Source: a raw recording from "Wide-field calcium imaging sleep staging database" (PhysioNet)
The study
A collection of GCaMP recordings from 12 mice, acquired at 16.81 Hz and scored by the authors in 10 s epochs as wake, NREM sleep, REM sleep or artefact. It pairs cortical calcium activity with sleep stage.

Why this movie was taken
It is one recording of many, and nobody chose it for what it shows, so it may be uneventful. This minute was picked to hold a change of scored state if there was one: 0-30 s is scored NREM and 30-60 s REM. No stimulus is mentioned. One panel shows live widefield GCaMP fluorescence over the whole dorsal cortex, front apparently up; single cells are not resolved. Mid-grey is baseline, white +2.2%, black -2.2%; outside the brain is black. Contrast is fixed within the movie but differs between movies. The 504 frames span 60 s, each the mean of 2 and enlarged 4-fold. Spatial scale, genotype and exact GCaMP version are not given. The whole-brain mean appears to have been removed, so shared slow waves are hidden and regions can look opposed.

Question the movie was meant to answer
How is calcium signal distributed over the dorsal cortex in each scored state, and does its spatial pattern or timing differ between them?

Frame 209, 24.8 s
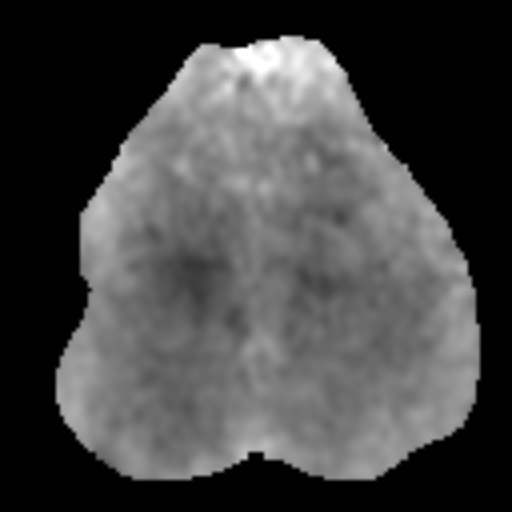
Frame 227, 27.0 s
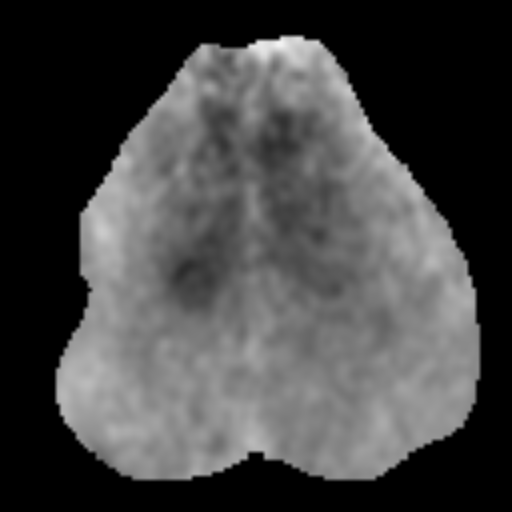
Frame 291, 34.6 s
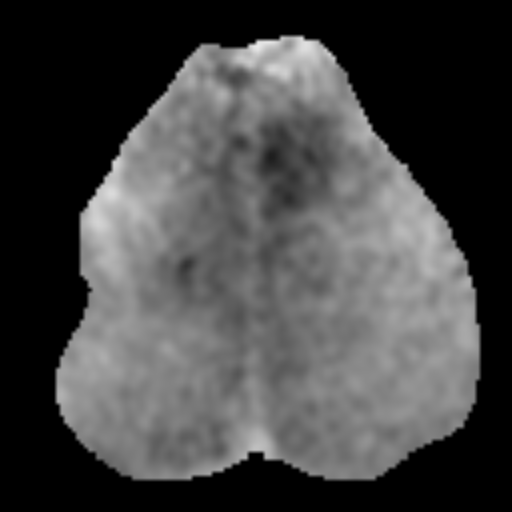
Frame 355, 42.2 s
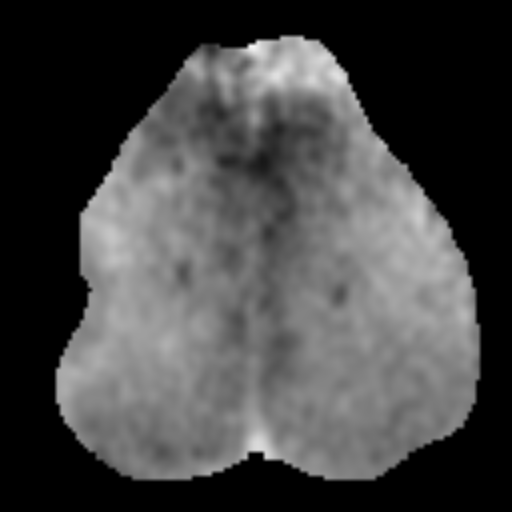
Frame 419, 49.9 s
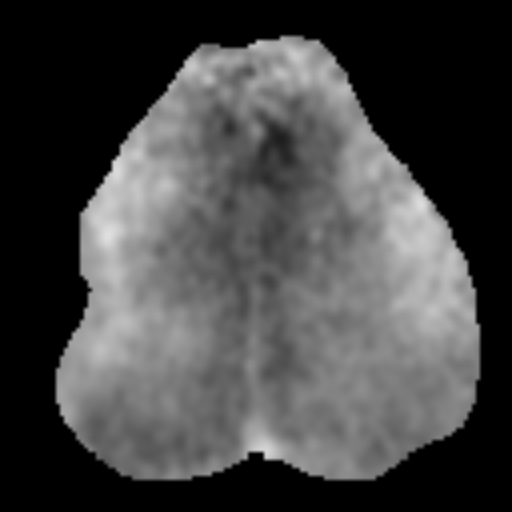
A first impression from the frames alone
Stereotyped bilateral drops lasting 0.1-0.2 s recur during scored REM. Step-by-step viewing showed medial, parietal and retrosplenial cortex dropping together at 30.9, 37.7, 39.6, 40.3 and 44.4 s. The maps were nearly identical; the first four cleared within about 0.12-0.24 s and the last over about 0.5 s. Ordinary NREM lows here last 0.3 s to seconds and change partners each time. GCaMP decay and blood volume rarely reverse this fast, so brain movement from REM twitches is a leading reading (inference). A cortex-wide burst tied to a phasic REM event, inverted by mean removal, is the more interesting alternative. Repeated frames limit how well the durations are known.

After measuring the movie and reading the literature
One-frame cortical dips in REM: probably artefact
Five times in one 30-second stretch scored as REM sleep, parietal and retrosplenial cortex of one mouse seemed to dim for a single video frame, but the same pattern flickers weakly in other states and the dips are too fast for the calcium dye, so movement or a lighting glitch is more likely than brain activity, although neither could be tested directly.

The cause cannot be tested directly here: there is no movement trace, reflectance channel, EMG or unsubtracted signal, and my shift estimate failed its control. What follows separates what is seen from what is argued.

Seen: five single-frame events in one of six movies, all in scored REM, at 31.0, 37.7, 39.6, 40.4 and 44.4 s. They stand 9-15 robust deviations above ordinary frame-to-frame change, against at most 5.8 in NREM. In all five, parietal and retrosplenial cortex of both sides dip, and frontal pole and edges rise, beyond anything in the NREM half. Maps agree at r = 0.79-0.90. Medial motor cortex and the sinus stay within their NREM range, so those parts of the first description fail.

The map is not a REM signature. With events removed, it is the leading fast mode of the same movie in NREM (r = 0.92) and REM (r = 0.94), and it resembles that of four of five other movies. Only the large size is confined to this REM stretch. Two other 30 s REM stretches, where at least 94% of injected copies were found, have none; 20 s in Ms8 has none either, but with only 46% sensitivity. All five falling in the REM half has a chance of 0.03, post hoc and assuming independence. That does not establish a link to REM.

Calcium kinetics argue against neurons. The change is 10% of peak a frame before and 16% a frame after, while the fastest Thy1-GCaMP6f line has a half-decay near 140 ms. Whichever sign the true signal had, one flank must be a decay.

Processing could have shaped the pattern. If the brain-wide mean was regressed out, as in the lab's earlier work, a uniform one-frame disturbance would leave central cortex dark and pole and edges bright. Each displayed frame averages two raw frames, so a single bad raw frame could suffice and would be halved. The excerpt is one minute, chosen for its state change, so the rate in REM is unknown.

Against this reading: the shared map could be a genuine ongoing neural mode (r = 0.89 with REM PC3); the patches look areal; only two of five events marginally match vessels; and an instrument fault has no reason to choose REM. The nearest opened paper reports spreading retrosplenial and visual activations in REM, stronger with facial movements, not one-frame dips. I put non-calcium origin at about 65%, a neural phasic event at about 20%, and a genuinely new finding at 6%.

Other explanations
The first three share the 65%.
1. Axial or fore-aft brain movement (twitch, startle, breath): about 30%. For: left-right symmetry r = 0.85, one-frame time course, clustering in REM, fine structure that repeats (pairwise 0.12-0.32 against random 99% of 0.10). Against: no movement measure; weak vessel match; 0 events in two other well-powered REM stretches.
2. Light, exposure or reflectance-correction glitch: about 27%. For: one frame, fixed map of (1 - weight) form. Against: an instrument fault has no reason to pick 14 s of REM.
3. Sideways rigid shift: about 8%. Against: the map is symmetric where a sideways shift should be opposed. The direct fit was insensitive.
4. Neural burst or pause tied to phasic REM, reshaped by mean removal: about 20%. For: timing, symmetric parietal-retrosplenial patches, map shared with an ongoing mode. Against: flanks too fast for GCaMP; no consistent lasting change (percentiles 0-94); not repeated.
5. Cardiac or respiratory blood-volume pulse: under 5%; gaps of 57, 16, 6 and 34 frames are not periodic.
6. Chance extremes of ordinary noise: under 5%; all 5 exceed every NREM frame in five regions. Chance placement in the REM half is a separate matter: 0.5^5 = 0.03, post hoc, events not independent.
The rest is unassigned.

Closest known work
Nearest opened: PMC9653484 (passages): cortex-wide calcium imaging in sleeping mice; transient REM activations of retrosplenial and visual cortex, stronger with facial movements, often spreading. Same: REM, retrosplenial, transient, global signal regressed. Different: activations that spread, not one-frame dips; motion judged negligible there. Left as new: only the one-frame dips with a fixed map, in 1 movie, and these are probably not neural.
PMC5648115 (opened, passages): same lab type of system, 16.8 Hz, reflectance-ratio correction, global signal regressed out to remove motion and cardiac pulsation; wake and ketamine/xylazine, no sleep.
PMC4177405 (opened, passages): Thy1-GCaMP6 half-decays of 140-510 ms.
PMC7758068 (opened, passages): NREM/REM haemodynamics with movement tracking; no one-frame events in the passages read.
PMC12119086, PMC7647397 (not opened; search openings only): background on optical contamination.

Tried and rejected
Repeated or spliced frames: none. Rigid-shift fit: returned about 0 for an injected 0.5 px shift in the first control, and output was then cut off, so not used. Vessel pattern: 0.09-0.31 with the midline, falling to -0.01 to 0.16 without it; inconclusive. Map as REM signature: rejected. Medial motor drop and sinus brightening: rejected. Lasting after-effect: not consistent. Not possible here: test against EMG, video, reflectance or full-rate frames.

